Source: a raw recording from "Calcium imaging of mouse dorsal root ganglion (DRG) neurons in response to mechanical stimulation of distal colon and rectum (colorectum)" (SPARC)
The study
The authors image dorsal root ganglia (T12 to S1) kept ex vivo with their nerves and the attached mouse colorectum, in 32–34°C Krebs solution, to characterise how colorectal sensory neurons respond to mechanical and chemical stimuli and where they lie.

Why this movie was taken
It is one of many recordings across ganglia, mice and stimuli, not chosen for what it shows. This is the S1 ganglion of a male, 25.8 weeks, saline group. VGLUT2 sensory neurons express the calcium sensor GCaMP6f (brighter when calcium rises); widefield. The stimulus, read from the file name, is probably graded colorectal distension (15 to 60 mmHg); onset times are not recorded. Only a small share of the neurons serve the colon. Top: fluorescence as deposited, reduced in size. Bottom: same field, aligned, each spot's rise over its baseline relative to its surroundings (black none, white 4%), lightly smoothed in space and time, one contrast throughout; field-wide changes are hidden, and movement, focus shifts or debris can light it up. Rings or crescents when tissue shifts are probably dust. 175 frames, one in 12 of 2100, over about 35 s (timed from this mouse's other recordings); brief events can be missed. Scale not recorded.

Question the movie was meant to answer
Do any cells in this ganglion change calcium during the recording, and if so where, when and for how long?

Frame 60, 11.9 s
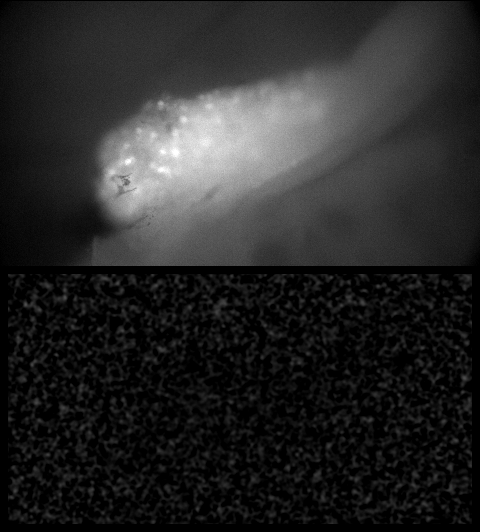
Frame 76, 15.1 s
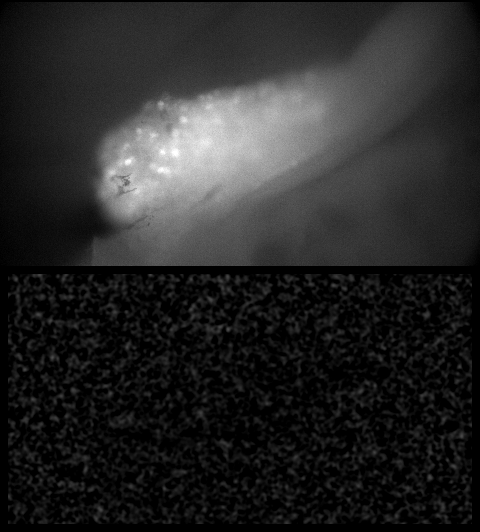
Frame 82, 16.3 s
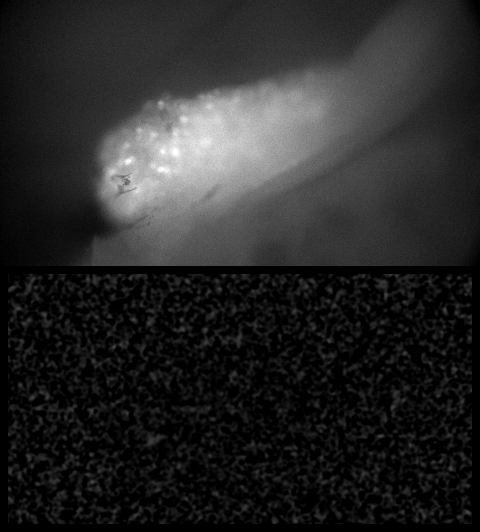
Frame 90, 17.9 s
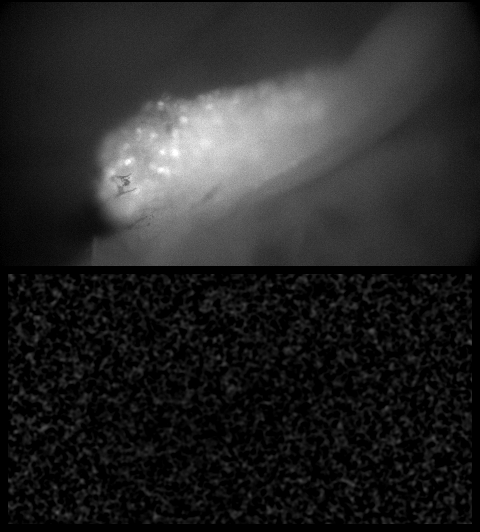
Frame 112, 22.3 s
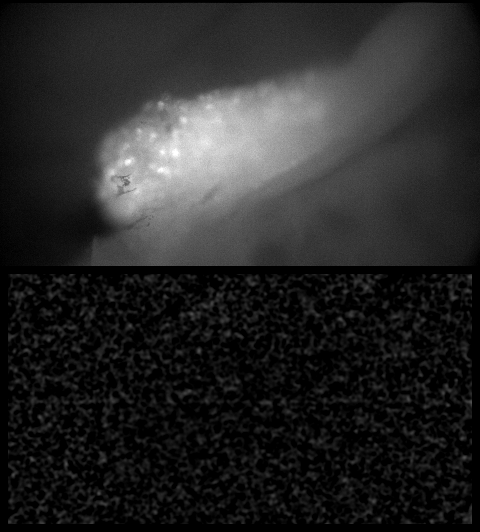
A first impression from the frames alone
The ganglion's shifts form a repeating pattern, about 5 s displaced and 1.6 s returned, that may record the missing distension timing. Seen: the shift times in the notes are about 11.3, 16.1, 17.7, 22.7, 24.3 and 29.2 s. They alternate between holds of about 4.8, 5.0 and 4.9 s and returns of about 1.6 s, giving a cycle near 6.5 s. The artefacts appear to grow from hold to hold: almost no seam line at 11.9 to 15.1 s, a faint one at 20.9 to 22.3 s, and a clear line with stronger arcs and an opened margin at 24.3 to 29.0 s. No further displacement comes near 30.8 s, when another cycle would be due. Established: the notes cite 5 s pressure steps in a closely matching protocol (PMC6513768), and the file name suggests 15 to 60 mmHg. Inference: a distending colon pulls on the ganglion through its nerve, so the three holds could be the three higher steps, with a first step from about 4.8 to 9.7 s too weak to show. Random stage or bath drift, which the notes rated equally likely, should not give near-equal holds. The notes treated the shifts separately and did not compare their spacing. A periodic pump or valve remains possible, and three cycles are few.

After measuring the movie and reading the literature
Ganglion shifts mark four colon distension steps
In all four distension recordings examined, the nerve ganglion was displaced four times for about five seconds each, so the unrecorded colon inflation times can probably be read from the pictures; the authors already report this movement as an artefact that they correct.

The colorectum stays joined to this S1 ganglion by its nerve, so inflating it may tug the ganglion. The first reader suspected that small shifts of the picture keep the missing inflation times. The shifts are real, and their timing fits the protocol.

The deposited frames have black rows at the top whose number changes, so the stack was probably aligned before deposit. The tissue is held nearly still and camera-fixed marks move instead. The margin is 1-2 px at 11.3-16.1 s, 2 px at 17.7-22.5 s, 3 px at 24.3-29.0 s and 1 px afterwards. Adding the residual shift, from a registration that recovered injected shifts of 0.1-3 px, reveals a weak first hold at about 4.9-9.6 s. The four holds average 0.25, 1.65, 1.91 and 2.78 px.

The timing is found in 4 of 4 distension movies, from three mice, and in 0 of 2 shear movies of the same ganglion, judged against phase-randomised traces (p = 0.003 each; shear 0.11 and 0.16). Growth is clear only in the two layers of this one ganglion; T12 shows it in its last two holds and T13 not at all. The shear movies do shift slightly, near 5 and 26.5-27 s, but not in four steps. An unrestricted fit separated T13 poorly from shear.

The source paper states 15, 30, 45 and 60 mmHg in 5 s steps, with valves run by the imaging program. That the holds are those pressures in ascending order is inference, and nerve traction is untested: no pressure log, raw stack or unstimulated movie was available. Alignment, rounding and size reduction can alter amplitudes and set the apparent 1 px flickers. They are unlikely to create the timing, which T13 shows without any margin. One frame in 12 was kept, so onsets are good to about 0.2 s, given the 35 s duration.

The movement itself is known. PMC7991386 reports shifts above 30 microns, up to 50 at 60 mmHg, and describes Figure 3C as the shift of every frame in a distension protocol; I could not view it. What remains new is practical: step times can be read from deposited files.

With these times, the movie's one clear cell is active before step 1, brightens again about 1 s after it begins and is silent at the three later steps, so it is not a simple distension-responsive neuron. Several flickering spots follow the motion and should not be read as calcium.

Verdict: a correct reading of an ordinary, already reported motion artefact, useful for analysing this dataset.

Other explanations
1. Bath pump or unrelated valve on the same clock: about 3 %. For: regular timing. Against: 0 of 2 shear movies of the same ganglion, four cycles only, growth in S1. There is no unstimulated recording to exclude it fully.
2. Random stage, focus or bath drift: below 1 %. Against: same timing in 4 of 4 distension files.
3. Product of the alignment or of our reduction in size: about 2 % for the timing, likelier for exact amplitudes. For: margins are quantised and flicker by 1 px. Against: T13 has no zero margin and T12 has one only in part of hold 4, yet both show the timing in residual shift.
4. Spontaneous colon contractions: about 1 %. Against: square onsets, a period shared by three mice; nifedipine in the Krebs of the closely related protocol.
5. Valve kick or bath movement instead of nerve traction, with the same timing: about 15 % as the mechanical route, not excluded.

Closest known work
PMC7991386 (opened), nearest: what appears to be the same laboratory's rig and protocol; reports and plots distension-driven ganglion shifts and corrects them. Left as new: only that the alignment residue in the deposited files still gives the step times.
PMC6513768 (opened, passages only): same 5 s pressure steps; says the ganglion must move no more than a few microns and uses computer-controlled valves to achieve this. In the passages read, no displacement trace.
Searches for motion as a stimulus-timing record found nothing closer; these were short searches and weak evidence of absence.

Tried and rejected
Seam contrast as a sub-pixel ruler: too noisy and contaminated in hold 1. Mapping cells locked to all four steps: none stands out in the main movie, only dust and edges. Of the automatically picked spots in the S1 and T12 distension movies, several follow the motion and not calcium. The one clear active cell (y 148, x 203) is bright at 0 s, before step 1, falls, brightens again near 6 s and is silent in steps 2-4; one rebound does not make it distension-driven. Shear movies are not motionless: both show a small sideways change near 5 s (0.06-0.07 px) and a 0.1-0.2 px shift near 26.5-27 s. Bright top camera edge: grows steadily in shear and distension movies alike, a camera effect. Unrestricted box fits give shear 0.86 and 0.77, close to T13's 0.95, so the restricted test with a null was added.

